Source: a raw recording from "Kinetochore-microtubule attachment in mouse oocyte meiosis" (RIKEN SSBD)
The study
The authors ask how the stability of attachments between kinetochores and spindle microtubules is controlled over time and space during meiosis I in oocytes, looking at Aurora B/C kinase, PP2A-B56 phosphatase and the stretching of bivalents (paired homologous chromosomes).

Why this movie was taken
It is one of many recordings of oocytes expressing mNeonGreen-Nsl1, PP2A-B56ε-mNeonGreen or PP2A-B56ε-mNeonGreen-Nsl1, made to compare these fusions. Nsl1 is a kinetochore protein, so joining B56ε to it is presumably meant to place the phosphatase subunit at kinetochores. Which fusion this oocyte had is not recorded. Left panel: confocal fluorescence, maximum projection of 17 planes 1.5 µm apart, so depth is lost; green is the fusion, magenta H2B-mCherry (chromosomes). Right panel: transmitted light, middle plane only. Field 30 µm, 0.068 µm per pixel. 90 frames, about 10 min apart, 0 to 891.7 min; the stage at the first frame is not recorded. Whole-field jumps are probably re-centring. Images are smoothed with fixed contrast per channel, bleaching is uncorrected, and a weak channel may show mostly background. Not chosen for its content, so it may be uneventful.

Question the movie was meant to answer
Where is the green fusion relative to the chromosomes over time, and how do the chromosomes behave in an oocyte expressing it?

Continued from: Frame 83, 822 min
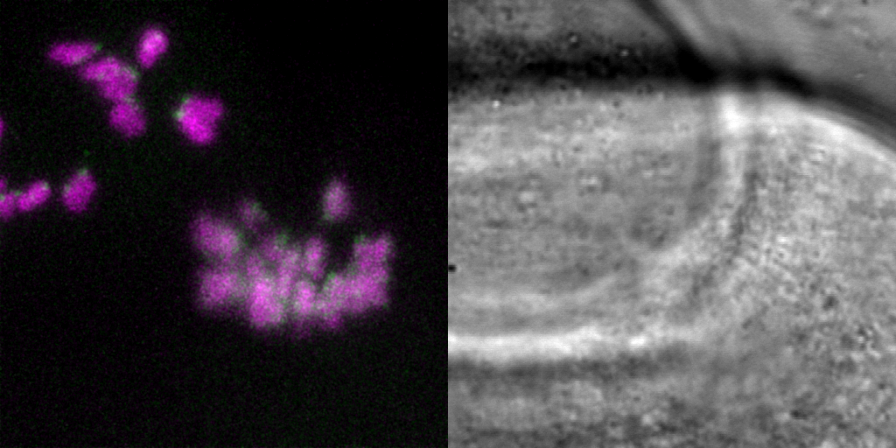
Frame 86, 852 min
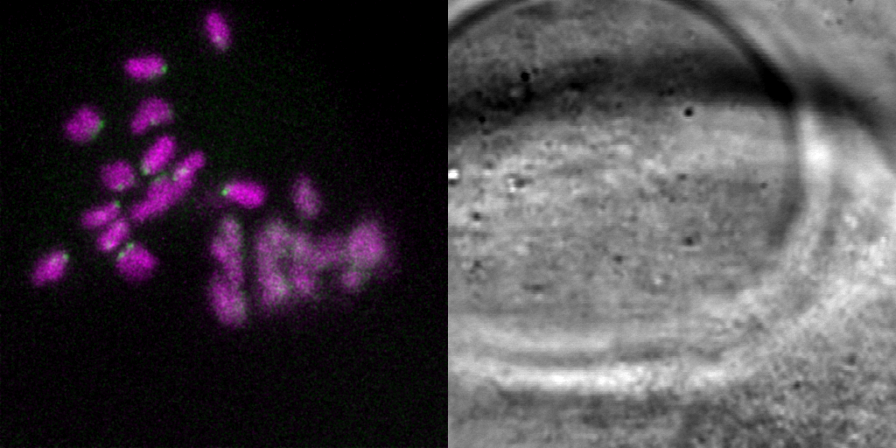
The two cells are probably rotating over one another, and neither shows a bipolar spindle that would support ordered segregation. The lobe's border sweeps several micrometres outward by 852 min, so its middle-plane outline now overlaps the other set in projection.

That set bows at 832 min, opens by 842 min and breaks into a separate column, a ring-like group and an end cluster by 852 min. The pieces are unequal and still fit within about 12 µm, so anaphase is unlikely; lost alignment or a tilted plate fits better. Their chromatin blurs, probably with depth, so fainter kinetochore foci do not show fusion release. The escaped rod nearly touches the row at 842 min and then stands just off it, so its earlier departure was not sustained and may have been mostly tilt.

In the lobe, clumps resolve by 842 min into similarly tilted rods, then draw into a looser oblique cluster. Briefly shared microtubule order is possible, but foci sit mostly at one end or side and face various directions, so stable biorientation is not evident. Some are close pairs, fitting joined sister kinetochores that retain the fusion.

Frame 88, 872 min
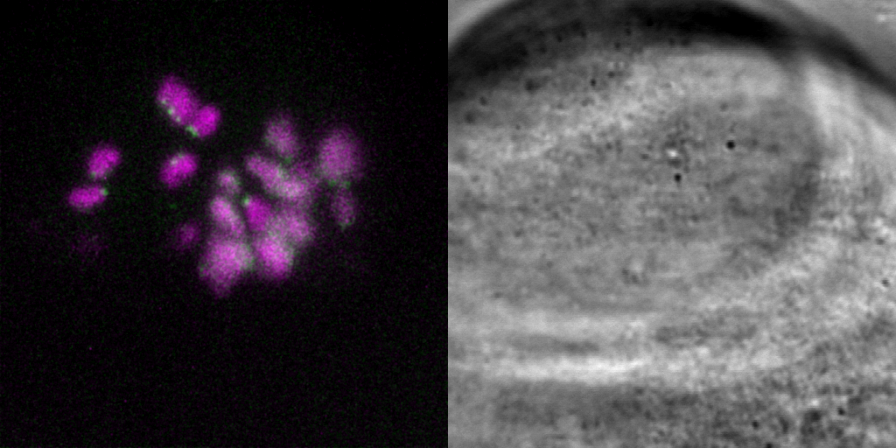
The two cells probably keep rotating over one another, and their sets of chromosomes increasingly overlap in projection without visible segregation. The lobe's border blurs and its edge facing the surrounding space changes shape. Of about a dozen bodies sharply visible in the lobe at 852 min, only about half remain clearly separate by 872 min. Some fade, probably leaving the imaged volume, while at least one sharp body now lies over the blurred set, so the drop is not chromosome loss.

The remaining lobe chromosomes keep regrouping. By 872 min a crowded group carries a line of kinetochore foci along one edge, while foci on nearby bodies face the space between them. This recalls the earlier rings and fits a small shared aster, still without a bipolar axis.

The other set no longer resembles a plate: its pieces form a rounded cluster about 11 to 12 µm across, with bodies in several orientations. Failed alignment or an end-on view could both produce this. Fusion foci persist on sharply imaged chromosomes, so it is still retained at kinetochores.

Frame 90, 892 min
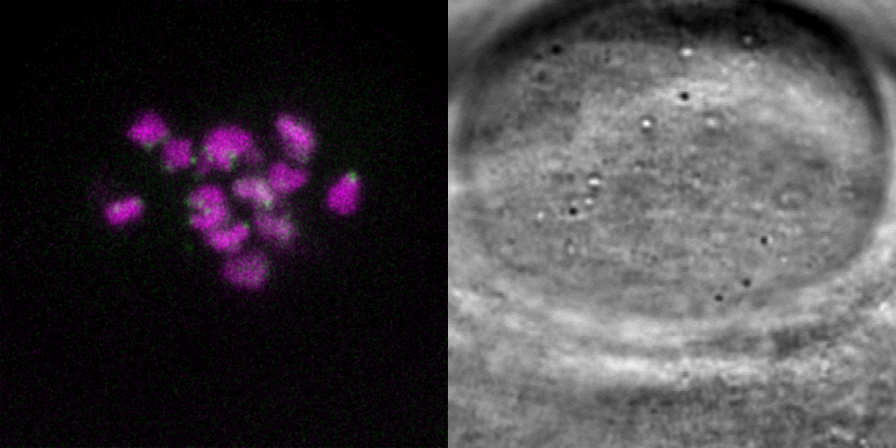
By the last frame the partition looks more like an oversized polar body than a near-equal cleavage. The lobe's outline now closes within the field as an oval about 29 by 20 µm, although the middle plane may miss its greatest width.

The chromosomes stay condensed but still form no stable spindle arrangement. By 882 min the central bodies draw into a column about 10 to 12 µm long; by 892 min it has loosened into about a dozen bodies or clumps scattered over 17 µm. All lie within the lobe's outline in projection, so the two cells' sets can no longer be told apart. A sharp body appears alone at one side, its fusion focus at one end, probably having entered the imaged volume. Other foci face various directions, so neither a common axis nor anaphase is evident.

The fusion thus remains at kinetochores to the end. The oocyte expressing it apparently bioriented most bivalents and separated homologues in meiosis I, yet never formed a compact plate first. Whether the fusion caused the incomplete alignment or the large lobe cannot be judged from this oocyte alone.

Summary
Meiosis I must attach each bivalent's homologous kinetochores to opposite spindle poles: Aurora B/C loosens wrong attachments and PP2A-B56 helps hold correct ones. At 0 min the oocyte is in prophase, its chromatin wrapped around the nucleolus. The nuclear envelope has broken down by about 50 min, and compact bivalents spread by 120 min, many outer ones turning their kinetochores inward, probably toward an unlabelled microtubule ball. Between 210 and 240 min bivalents stretch along a common axis, so a bipolar spindle has probably formed. A rough plate assembles by 271 min, but outliers remain and it never becomes compact.

Homologues begin to separate between about 331 and 341 min: kinetochores lead the shorter bodies away from a new band of fusion, probably at the central spindle. The band condenses by 361 min into a bright body crossed by lagging chromatin. From 431 min one chromosome set lies on each side of it and a border divides the cytoplasm, so the cell has probably partitioned into oocyte and oversized polar body. The lobe's chromosomes disperse and keep regrouping without a lasting axis. The other set forms a rough plate from about 601 min, which loosens after 792 min. At 892 min neither has visibly segregated again.

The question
The movie answers this largely. The fusion shows only faint foci at 0 min, then marks chromosome edges or ends as expected for kinetochores from about 120 min, through stretching at 240 min and after division (581, 792 and 892 min). At anaphase it also gathers between the separating sets (341 min) and stays as a bright body at the division cleft until about 751 min. Foci missing at 351 min coincide with blurred chromatin, so they do not show release. Chromosomes condense, apparently biorient by 240 min, align incompletely, separate from about 341 min with stragglers, and then disperse in the lobe. Kinetochore position alone cannot identify the fusion, because Nsl1 or B56ε could produce it. Without a matched control, an identified construct or labelled microtubules, the incomplete alignment cannot be attributed to the fusion.

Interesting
First, the midzone signal hints at which fusion this is. PP2A-B56 acts with KIF4A at the anaphase central spindle in other cells (PMC7108865). In sibling recordings, one oocyte shows a bright body at the division site without visible kinetochore foci, and another shows both. Kinetochore plus midzone signal most simply fits PP2A-B56ε-mNeonGreen-Nsl1. Confidence is moderate for the midzone and low to moderate for identity; identified constructs imaged with PRC1 or microtubule markers would test it.

Second, anaphase begins nearly five hours after nuclear breakdown, without a compact plate. A sibling oocyte with strong kinetochore foci formed a tidy plate and took about seven hours, while two others took five to six. The spindle checkpoint may therefore have been satisfied early here. Confidence is moderate for timing and low for cause; matched controls with Mad2 and securin reporters, plus Aurora or phosphatase perturbation, would test this.

Third, the lobe reaches about 29 by 20 µm at 892 min, and its chromosomes repeatedly form rings with inward-facing kinetochores (561 and 701 min), then scatter. In Nampt-depleted mouse oocytes, slow midzone movement after anaphase onset lets furrows cut deep and makes large polar bodies (PMC7341875); something similar could apply here. I am fairly confident of the partition and regrouping, less so of causes or of asters, since the lobe may rotate. Whole-cell imaging with membrane, actin and microtubule markers and 3D kinetochore tracking would decide.

